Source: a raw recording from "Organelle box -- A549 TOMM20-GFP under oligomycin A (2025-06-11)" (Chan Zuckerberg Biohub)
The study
Live, uninfected A549 human lung adenocarcinoma cells, GFP-tagged at endogenous TOMM20 (mitochondrial outer membrane), were given oligomycin A (0.5 or 5 µM), which blocks mitochondrial ATP synthase, or DMSO vehicle, about 3 h or 21 h before imaging. Nine fields were filmed per condition.

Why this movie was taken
It is one field of well 03, given 5 µM oligomycin A 21 h before the first frame, to be compared with vehicle, the lower dose and shorter treatment. It was not chosen for what it shows. Top left: TOMM20-GFP. Top right: brightfield, one plane. Bottom left: nuclear stain. Bottom right: merge, GFP green, nuclei magenta. There are only 3 frames, at 21, 22 and 23 h after treatment, so cells can move, divide or detach unseen between them; no pre-treatment frame is included. Scale 0.349 µm per pixel. Spinning-disk confocal; GFP is a maximum projection that may not span the whole cell depth. Fluorescence has fixed contrast, gamma 0.7, and may saturate. Bleaching, drift and focus are uncorrected. Fields of one well may overlap and are not independent replicates.

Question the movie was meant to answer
What do the mitochondria, nuclei and cell shapes look like after long exposure to 5 µM oligomycin A, and do they change over the next two hours?

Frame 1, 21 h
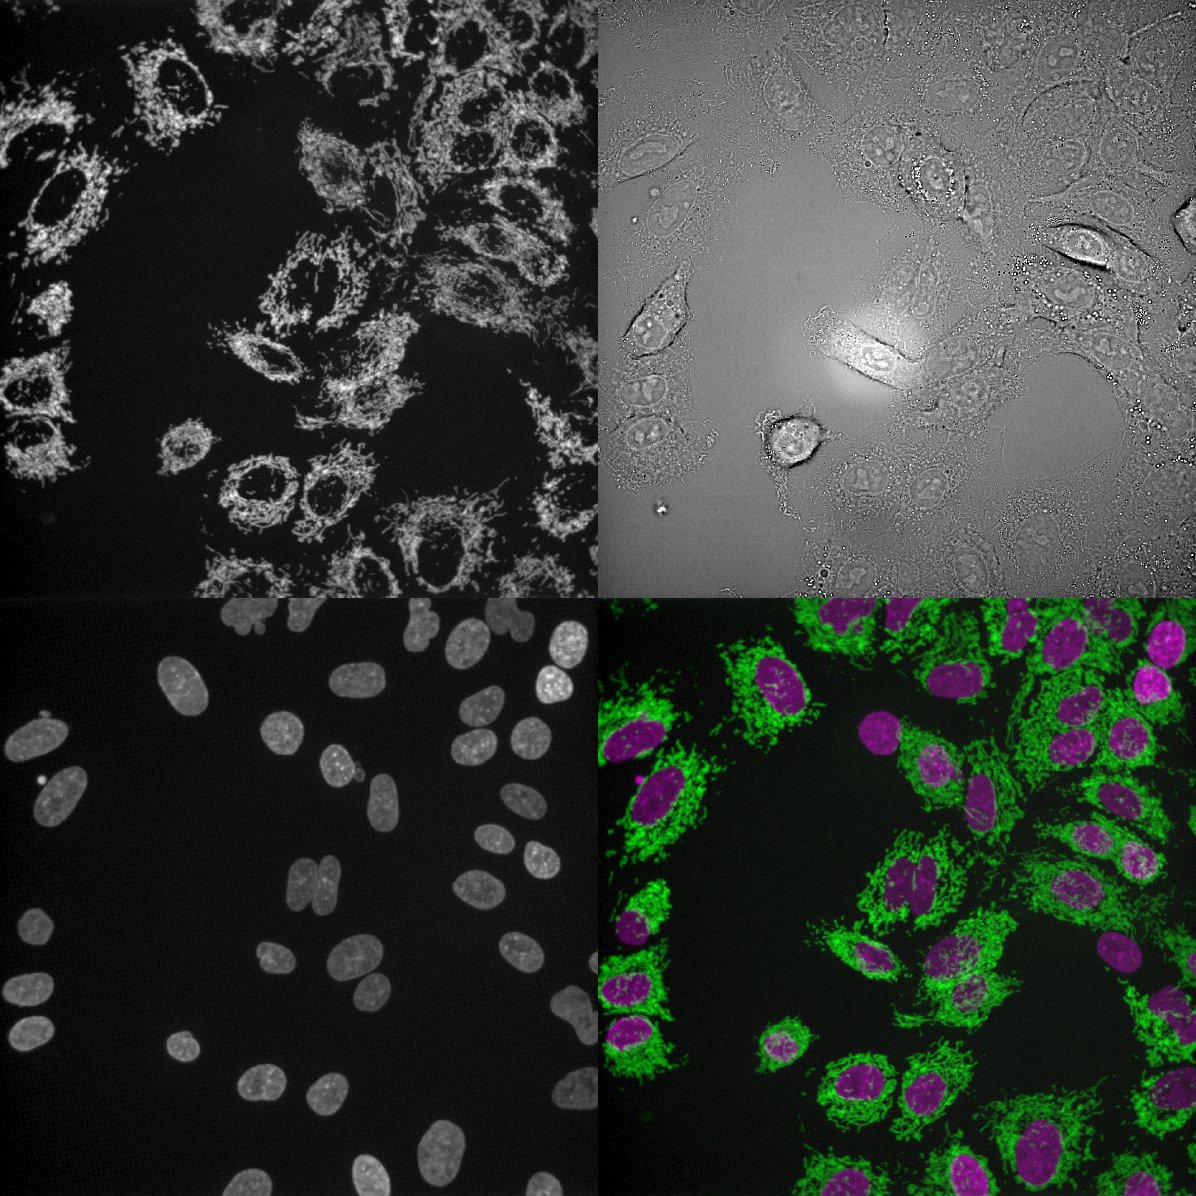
A549 cells carry GFP on endogenous TOMM20, an import receptor of the mitochondrial outer membrane, so the signal maps where mitochondria lie and how they are shaped, not their potential or ATP output. Normally, respiration pumps protons out of the matrix and ATP synthase lets them back in to make ATP, while fusion and fission remodel the network. Oligomycin blocks that return path. In other work, highly glycolytic tumour cells keep making ATP without it (PMC6255871), and in fibroblasts oligomycin alone caused OPA1 cleavage and partial fragmentation within hours (PMC11089353).

After 21 h at 5 µM, most cells here remain attached and spread, with intact interphase nuclei and visible nucleoli. Their mitochondria crowd around the nucleus as threads and branching tubules, with looser pieces toward the periphery; they have neither collapsed into dots nor disappeared. One vehicle field at the same hour has similar thread-like mitochondria, so any lasting effect of the drug on their shape is not obvious here. A few cells are contracted and refractile, one trailing a strand beside a small, compact nucleus, which suggests stress or weakened adhesion but not proven death. One mitochondrial ring encloses two abutting nuclei, and some nuclei are lobed or have small satellites; vehicle cells show lobed and satellite-bearing nuclei too. At least two nuclei lack clear surrounding TOMM20, probably in cells that express little or none of the tag.

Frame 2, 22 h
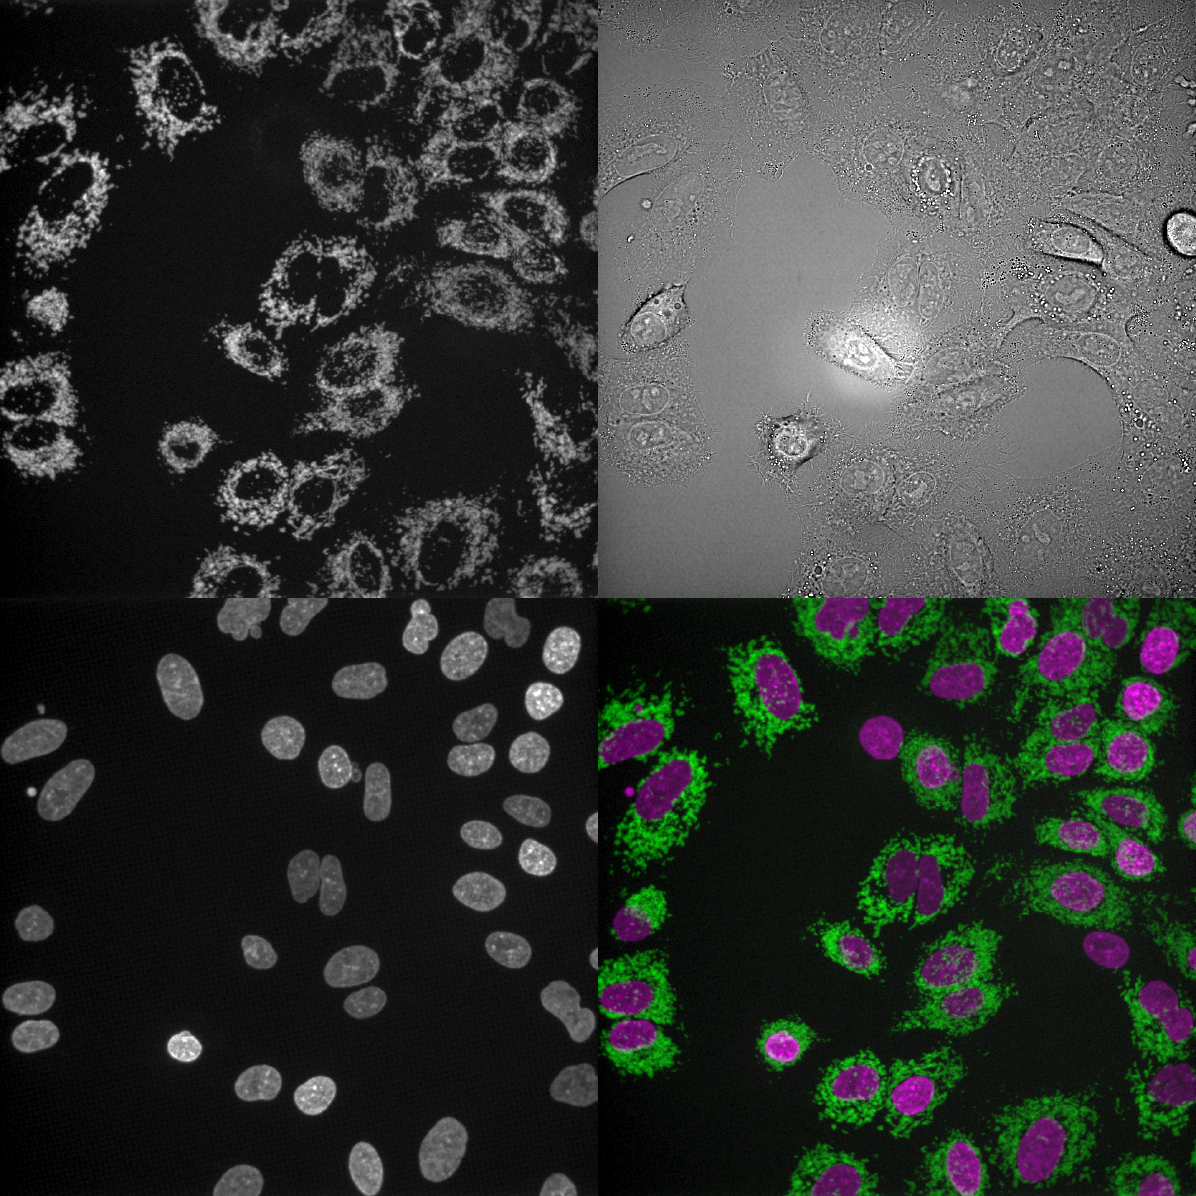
Mitochondria fragment across most of the field within this hour: the TOMM20-marked threads become mostly short rods and granules, about a fifth shorter on average, still gathered around the nuclei. Fission has probably outpaced fusion, perhaps through DRP1 constriction and stress-induced OPA1 cleavage, though neither is measured and swelling could add to the granular look. One cell of a touching pair keeps clear tubules beside its granular neighbour, so blur alone is an unlikely cause. Vehicle cells also shorten their mitochondria during their first hour of imaging, though less uniformly, and many keep tubules. Part of this change is therefore probably a shared stress, such as light or stain; oligomycin may worsen it, but single fields cannot establish that.

Most cells stay spread, and nuclear areas are unchanged. The contracted cell has lost its long trailing strand and its nucleus stains about twice as brightly. That nucleus has not shrunk, so it has probably taken up or retained more dye rather than simply compacting its chromatin. The tubule-bearing cell's nucleus brightens as much, so this rise does not track fragmentation. At the field edge, a cell that was already contracted is now round, with an undivided nucleus and no condensed chromosomes in view, which favours weakened adhesion over mitosis.

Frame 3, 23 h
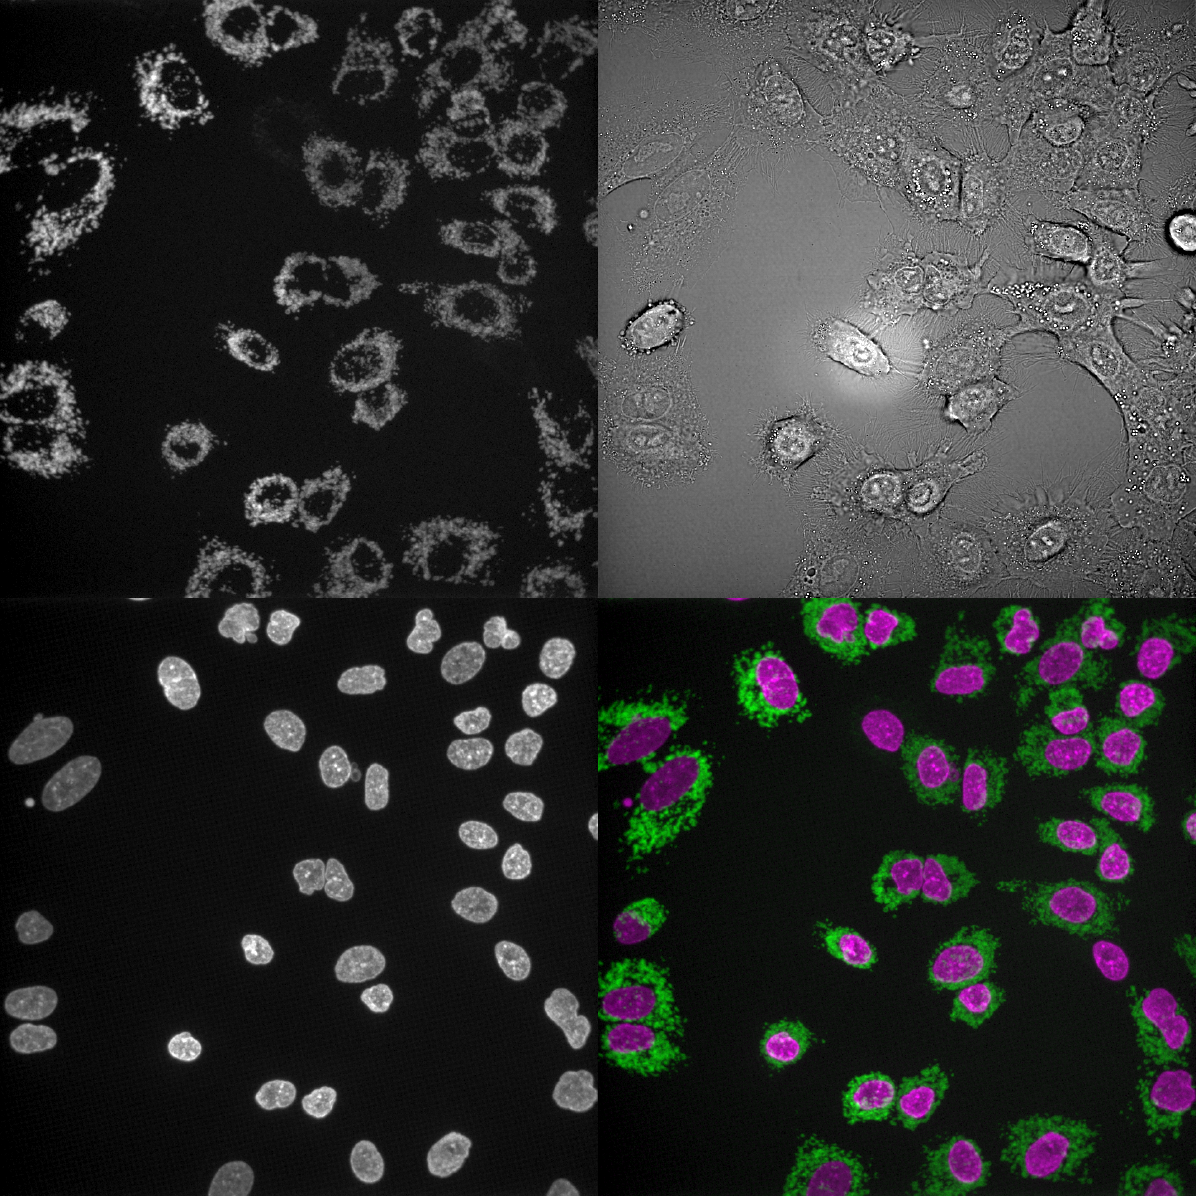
Cells across much of the field now retract: margins pull in, leaving spiky retraction fibres, and TOMM20-marked mitochondria draw closer to the nuclei as granules and clumps. Nuclear outlines are about a fifth smaller than at 21 h and many crease; one near the upper edge becomes sharply multilobed. Probably adhesions are weakening against cortical tension; as a cell stops spreading, its nucleus can thicken and the spare area of its lamina return to folds (PMC10308086).

Nuclear stain nearly doubles in brightness, and the total per nucleus also rises, by about 40%. Shrinkage alone should not add stain, so dye uptake or retention has probably increased too. One cell rounds into a compact oval while its nucleus barely brightens, so the two changes can separate.

The response is uneven. The pair with large, pale nuclei and another pair along the same edge stay spread, although their mitochondria are largely granular. Two nuclei without clear TOMM20 signal also shrink and brighten, so strong tag expression is not required. Lower GFP in nearly all cells may partly reflect bleaching rather than mitochondrial loss. The small contracted cell keeps an unfragmented nucleus and mitochondrial ring, so death remains unproven.

A vehicle field retracts just as severely two hours into imaging, and nuclei brighten in another whose cells mostly stay spread. Retraction and brightening therefore do not require oligomycin.

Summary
Respiration pumps protons out of the mitochondrial matrix, and ATP synthase normally returns them while making ATP. Oligomycin blocks that return, so surviving cells must rely largely on glycolysis. TOMM20 shows mitochondrial position and shape, not potential or ATP.

At 21 h most cells were spread, with smooth interphase nuclei and perinuclear, thread-like mitochondria. By 22 h mitochondria had shortened into rods and granules across most of the field, while most cell outlines and nuclear areas changed little. By 23 h many cells had retracted, leaving fibres, and their nuclei were about a fifth smaller, nearly twice as bright and often creased. Probably fission first outpaced fusion, then adhesions yielded to cortical tension and nuclei lost the spreading that had kept them flat. Total stain per nucleus also rose, so brightness is not a measure of chromatin compaction alone.

The pair with large, pale nuclei stayed spread although their mitochondria were largely granular. No division or clear apoptotic fragmentation was seen, and nearly all nuclei remained.

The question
After 21 h in 5 µM oligomycin, the first frame shows mostly attached cells, intact nuclei and perinuclear, thread-like mitochondria, with a few contracted cells. A vehicle field at the same hour has similar thread-like mitochondria. The treated cells do change over two hours: mitochondria fragment by 22 h, and many cells and nuclei contract by 23 h.

These changes cannot be read as a specific effect of oligomycin. In a field given vehicle for 3 h, cells also shortened their mitochondria, then retracted and shrank their nuclei at least as much by the third frame. In a 21 h vehicle field, mitochondria shortened more mildly and many nuclei doubled in brightness, but most cells stayed spread. Light, stain, temperature or medium during imaging is therefore a likely shared cause, not yet identified. The drug may make it worse: fragmentation looked more complete here than in vehicle, and a field given 5 µM for only 3 h was already granular at the start and blebbed by the end. With one or two fields per condition and different cell densities, that comparison is only suggestive. Focus and bleaching also limit fine shape and brightness comparisons.

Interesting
1. Fragmentation precedes contraction and may not suffice for it: the pair with pale nuclei fragments yet stays spread. I am fairly sure of the order, less of its meaning. Film every few minutes, with DRP1 inhibited or depleted, and see whether cells still retract.

2. Nuclear brightening and contraction can separate. The small contracted cell's nucleus doubled in brightness without shrinking and stayed whole at 23 h; another cell rounded up while its nucleus barely brightened; and vehicle nuclei brightened in spread cells. Continued dye uptake, a leakier membrane or weaker dye efflux could explain this; pumps such as ABCG2 export some DNA dyes (PMC5381900), but the stain here is not named. I am confident that dye signal increased, not of why. Compare with a tagged histone, add a membrane-integrity dye and block efflux.

3. The late retraction in vehicle points to stress from the experiment itself. It could be light, the DNA stain or conditions on the stage; I am confident the drug is not required, but not which of these acts. Image matched vehicle and drug fields once only, at 21 or at 23 h, with and without stain or repeated light. If fields seen only at 23 h stay spread, repeated imaging is responsible; a difference remaining there would be the drug's own effect.

